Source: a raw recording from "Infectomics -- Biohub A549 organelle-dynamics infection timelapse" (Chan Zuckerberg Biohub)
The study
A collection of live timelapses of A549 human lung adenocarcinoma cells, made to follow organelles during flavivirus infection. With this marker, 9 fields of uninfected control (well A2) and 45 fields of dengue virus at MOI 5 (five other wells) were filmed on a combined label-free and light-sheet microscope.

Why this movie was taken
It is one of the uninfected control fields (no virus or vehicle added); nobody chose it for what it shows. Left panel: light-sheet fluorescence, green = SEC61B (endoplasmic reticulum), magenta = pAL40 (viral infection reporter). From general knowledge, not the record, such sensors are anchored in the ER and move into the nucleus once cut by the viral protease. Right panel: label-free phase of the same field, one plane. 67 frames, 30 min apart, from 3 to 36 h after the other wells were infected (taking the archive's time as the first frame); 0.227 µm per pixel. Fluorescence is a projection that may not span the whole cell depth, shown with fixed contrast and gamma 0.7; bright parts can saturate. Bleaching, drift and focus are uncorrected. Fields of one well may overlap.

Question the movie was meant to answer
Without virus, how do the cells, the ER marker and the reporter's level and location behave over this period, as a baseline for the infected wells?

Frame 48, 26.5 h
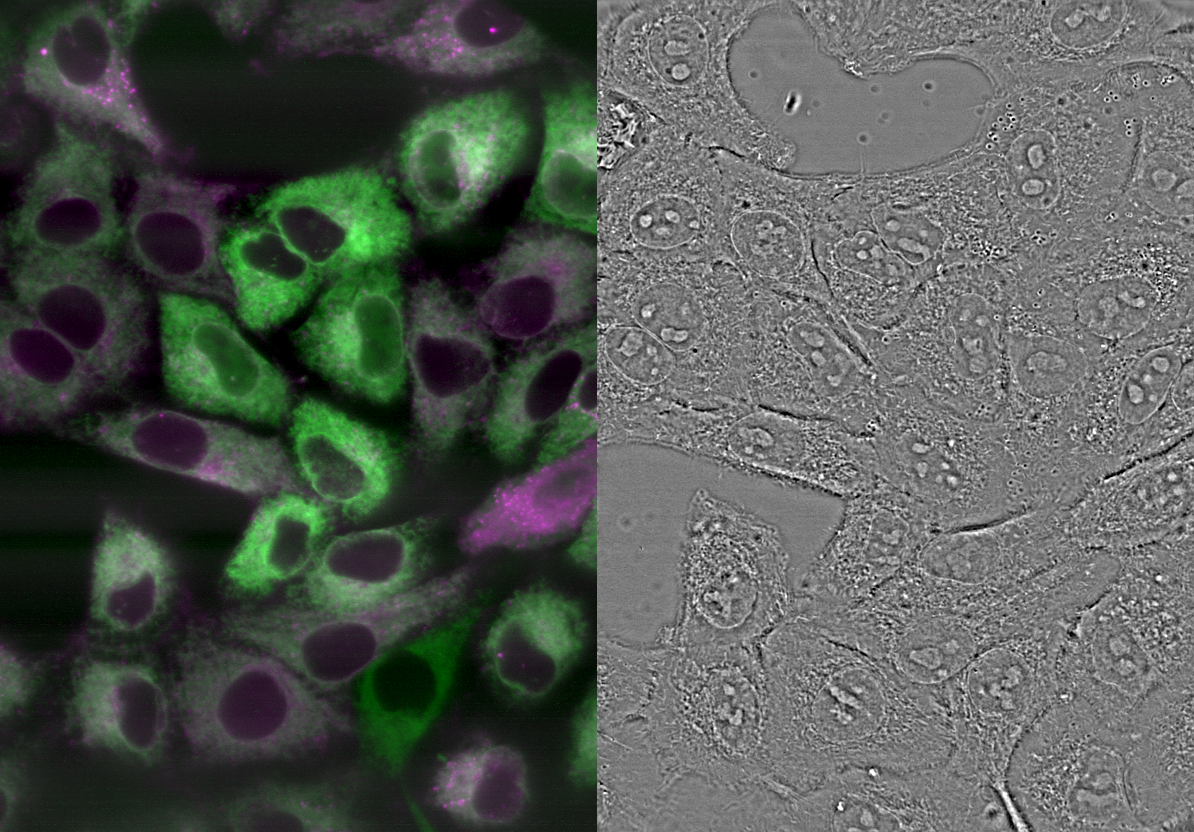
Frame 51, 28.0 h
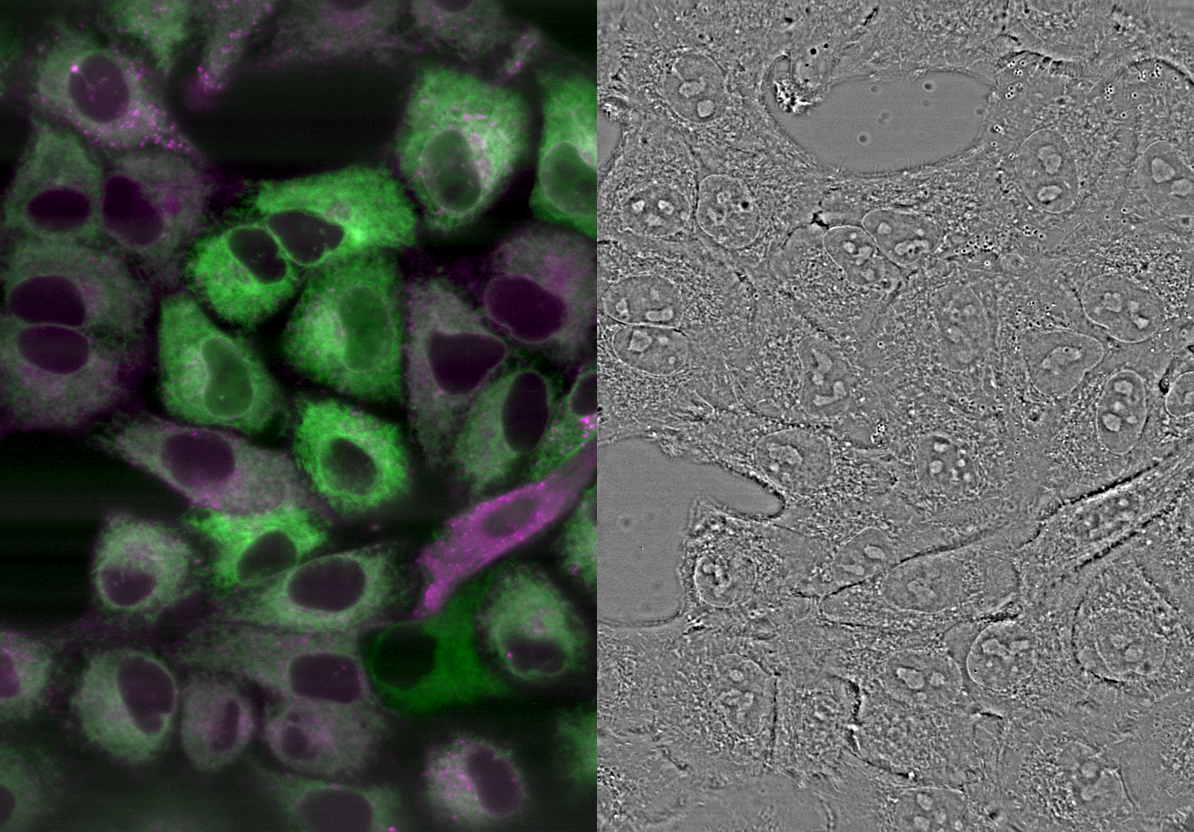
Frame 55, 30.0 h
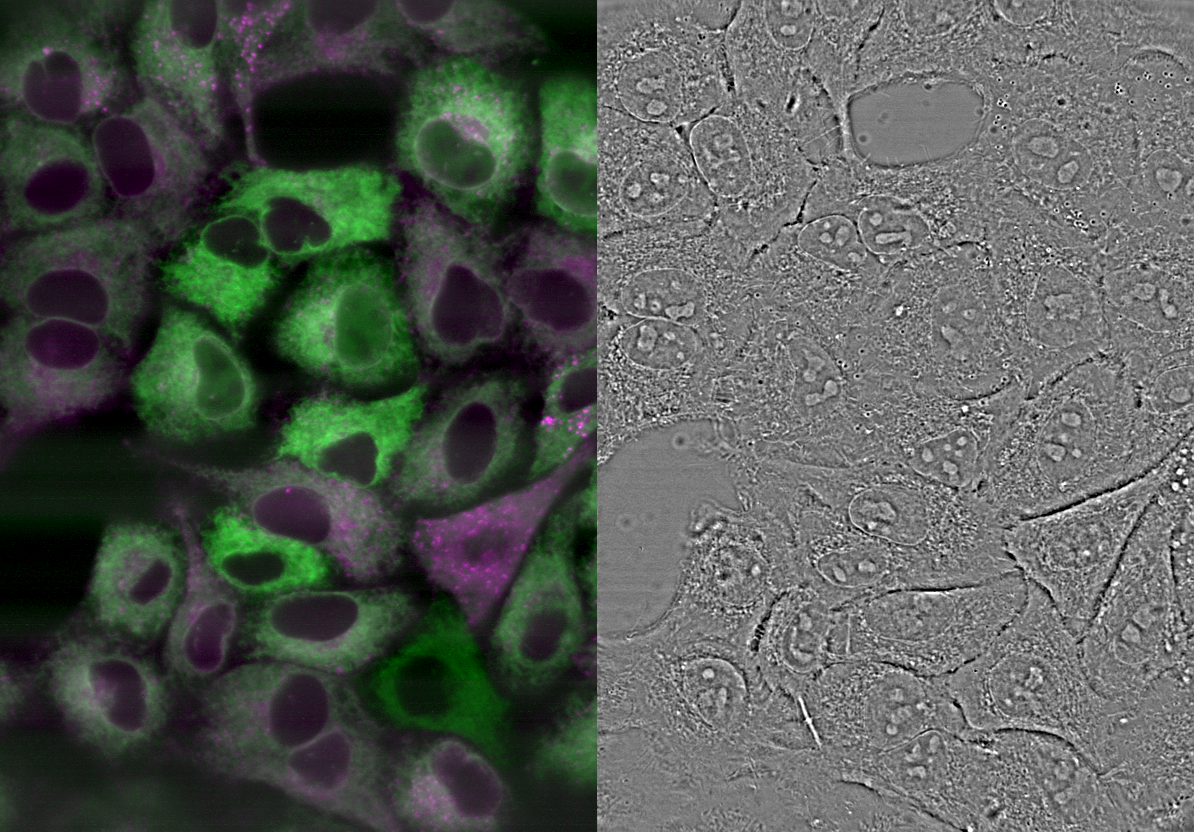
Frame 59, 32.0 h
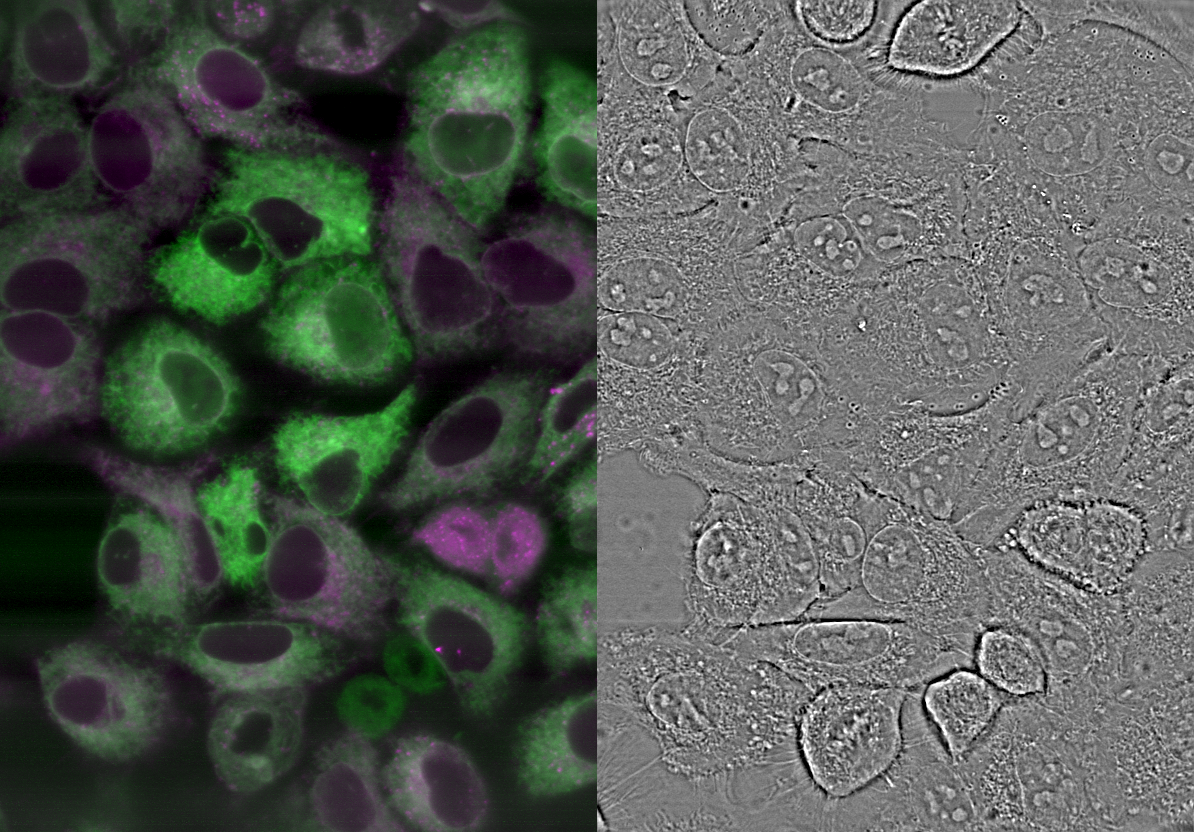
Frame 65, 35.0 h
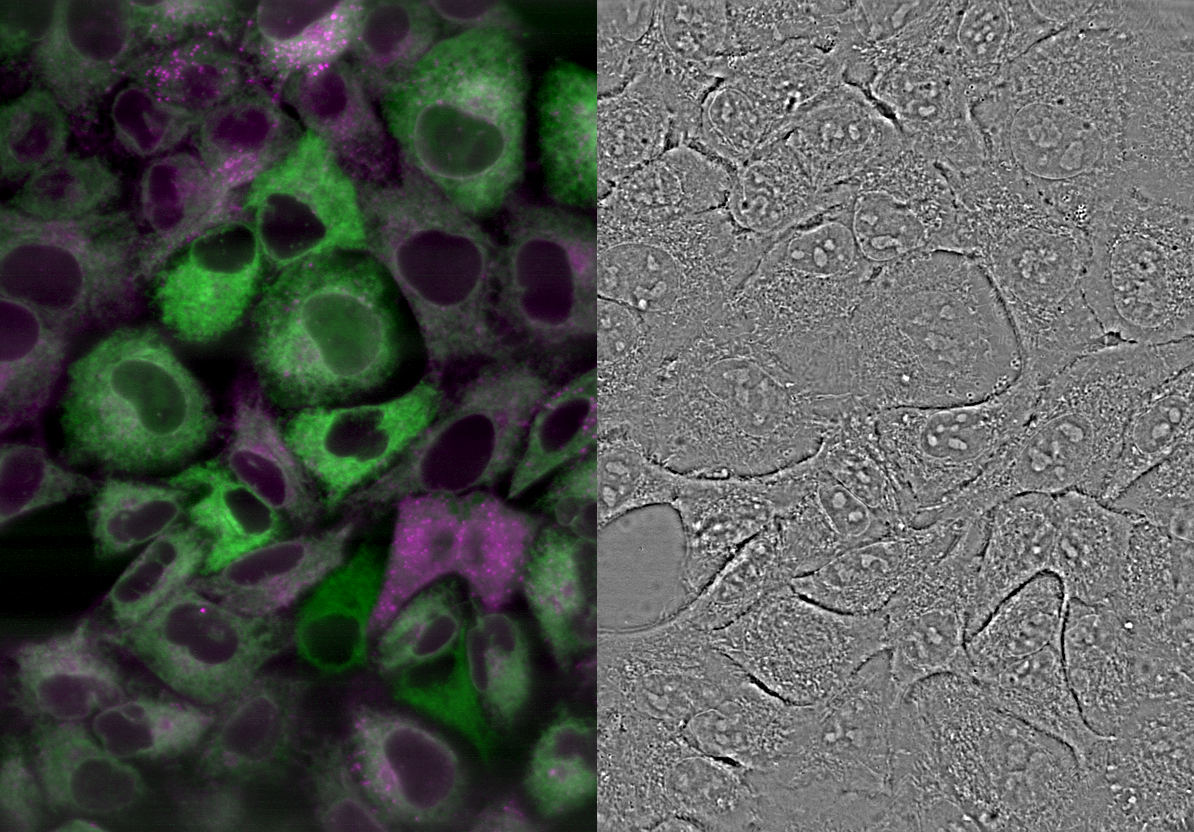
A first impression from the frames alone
Nuclear pAL40 rises while a cell squeezes between neighbours: possible transient nuclear envelope rupture. Seen: as the cell moves between its neighbours with a thin trailing tail, its nuclear pAL40 rises (my earlier measurement: about 0.4 to 0.8 of cytoplasm by 29 h) and then eases, while nuclear SEC61B stays low. At 29-30 h a discrete bright pAL40 spot also sits at the nuclear margin. Known: in other cells, confined migration can rupture the nuclear envelope, mixing cytosol and nucleoplasm for minutes to hours before repair. Inference: a small soluble reporter pool leaked in during squeezing and cleared slowly. This would be a virus-free route to a false positive in a protease reporter. It would matter more in infected wells if infection weakens nuclei.

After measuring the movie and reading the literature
Brief nuclear glow is overlap, not a rupture
In one uninfected cell the infection reporter seemed to enter the nucleus for about an hour and a half, but the ER marker rose in the same place, the signal was patchy and the nucleus was not measurably squeezed, so it is most simply the cell's own cytoplasm overlapping the nucleus in the projected image rather than a torn nuclear envelope.

The test that would settle rupture, single z planes or a free nuclear marker, cannot be run on these projected files. What can be measured argues against it.

The reader saw pAL40 rise in the nucleus of one cell passing between neighbours. The rise is real: from about 20 to 34-35 linear units at frames 53-54 (29-29.5 h), back to 22 by frame 56. The features that suggested rupture fail. SEC61B, an ER membrane protein, rises in the nuclear area at the same frames, about 1.8-fold over frame 52, and the surrounding cytoplasm brightens too. The marginal spot was there about 7.5 h earlier and persists afterwards. The nucleus is rounder during the rise than at frames 48-50, when it was elongated without one, and a similar nucleus/ring ratio (0.70-0.72) occurred at frames 43-44. At frame 53 the signal grades into bright juxtanuclear cytoplasm, and at frame 55 it halves across one nucleus, in both channels; a leaked soluble protein should spread evenly.

Comparable rises occur in all four uninfected movies measured. With links long enough to recover the reported event, 22 of 22 such nuclei also rose in nuclear SEC61B, and the event's green share sits within their range; only 5 of 22 were clearly more elongated. These fields share a well and may overlap. In the infected movie, nuclei with real reporter reach pAL40 118-168 with SEC61B only 12-15, which also rules out bleed-through.

Several measurements go the other way. At frame 54 the nucleus is nearly even, as a leak would be, and its green share is below the median of the 22. The overlap relation from frames 50-52 predicts frames 53-55 within about two units, but other training frames leave 3 or 7 units unexplained, and it fits frames 56-61 poorly. Row-dependent shading partly matches the position of the rise.

The projection itself could therefore have produced the finding, and most likely did (about 80%): cytoplasm and ER overlap the nucleus as the tail retracts and the cell body draws in. The co-rise is seen; the thickening is inferred. A small leak is not excluded (about 5%).

No paper accompanies the record. The nearest known work, PMC9640912, already corrects for non-specific nuclear signal by taking reporter relative to ER signal in the same nuclear region. Rupture in confined migration is well known, but nothing here requires it. The practical lesson is modest: in fields like these, score the reporter against SEC61B in the same nuclear area, not against cytoplasm alone.

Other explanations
1) Transient nuclear envelope rupture letting in a soluble reporter pool (about 5%).
- For: transient rise; nearly even f54; possible red excess of 2-7 of about 34 units.
- Against: SEC61B rises too, gradients at f53 and f55, nucleus no more deformed than before, long-standing spot. Uncleaved pAL40 is thought to be membrane-anchored, so a leak needs a soluble pool, which has not been shown.

2) Row-dependent light-sheet shading or background subtraction as main cause (about 10%; may also contribute).
- For: background level varies by row, and nuclear profiles partly collapse by image row near y=490-510.
- Against: at the same row (y about 525) f54 and f56 differ, about 30 v 21, and local row background changes by only a few units.

3) Slow nuclear entry or cleavage without virus (about 2%).
- Against: it reverses within 1.5 h, and infected nuclei reach 118-168 with green of 12-15.

4) Wrong cell: a newborn daughter with a tail passes nearby (f52-58).
- Its nucleus/ring ratio is high (0.68-0.79) from mitotic exit and shows no transient rise (nuclear pAL40 22-25, f52-58). Outlines from f57 on are poor. It does not match the described spot and 0.4 to 0.8 rise.

The remaining few per cent are unspecified causes.

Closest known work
- Nearest, PMC9640912 (FlavER dual reporter, DENV, U2OS; passages opened). Same: ER-anchored, protease-released NLS reporter plus an ER marker, live imaging, uninfected control. Its Methods state that, to account for non-specific nuclear fluorescence from the widefield microscope, reporter intensity was taken relative to ER signal in the same nuclear region. That is the same kind of artefact and the correction supported here. It reports no nuclear translocation in mock cells. Differs: widefield, another construct and cell line; transient rises in moving cells are not described in the passages read. What is left as new: only that the overlap can fluctuate about 1.6-fold over an hour in light-sheet projections of A549, a technical detail.
- PMC5896979 (automated detection of nuclear envelope rupture in channels; passages opened). NLS-GFP spills out and returns, normalised to H2B; A549 among the cells used. Differs: defined constrictions, rupture marker, imaging every 2-10 min.
- PMC8750110 and PMC12583611 (rupture in confined migration; search listing only, a check, not opened). Same proposed mechanism; no viral protease reporter in the text shown.
- PMC8657813 (compression-driven interphase ruptures; search listing only, a check, not opened).

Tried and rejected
- Whole-field intensity, saturation or focus change at f53-54: none.
- Row shading as sole cause: only a partial match, not fully excluded.
- Neighbour spill and red-to-green bleed-through: rejected.
- Link with nuclear deformation: correlation of nuclear pAL40 change with aspect change is -0.14 to 0.07 in four movies, against 0.61 to 0.82 with nuclear SEC61B change. 5 of 22 rises did come with a more elongated nucleus.
- Tracker sensitivity: the first version (28-px link, a check, 15 nuclei) did not list the reported event, because the nucleus moves about 45 px between f52 and f53. Re-run with a 58-px link it lists the event at f54 and 22 nuclei in all. The 28-px re-run gave 14 rather than 15, a small difference between the two linking scripts. Longer links can swap cells, so the count is approximate.
- Not run because impossible here: z planes, rupture markers, a known rupture as positive control. The only positive control is cleaved reporter in infected nuclei.

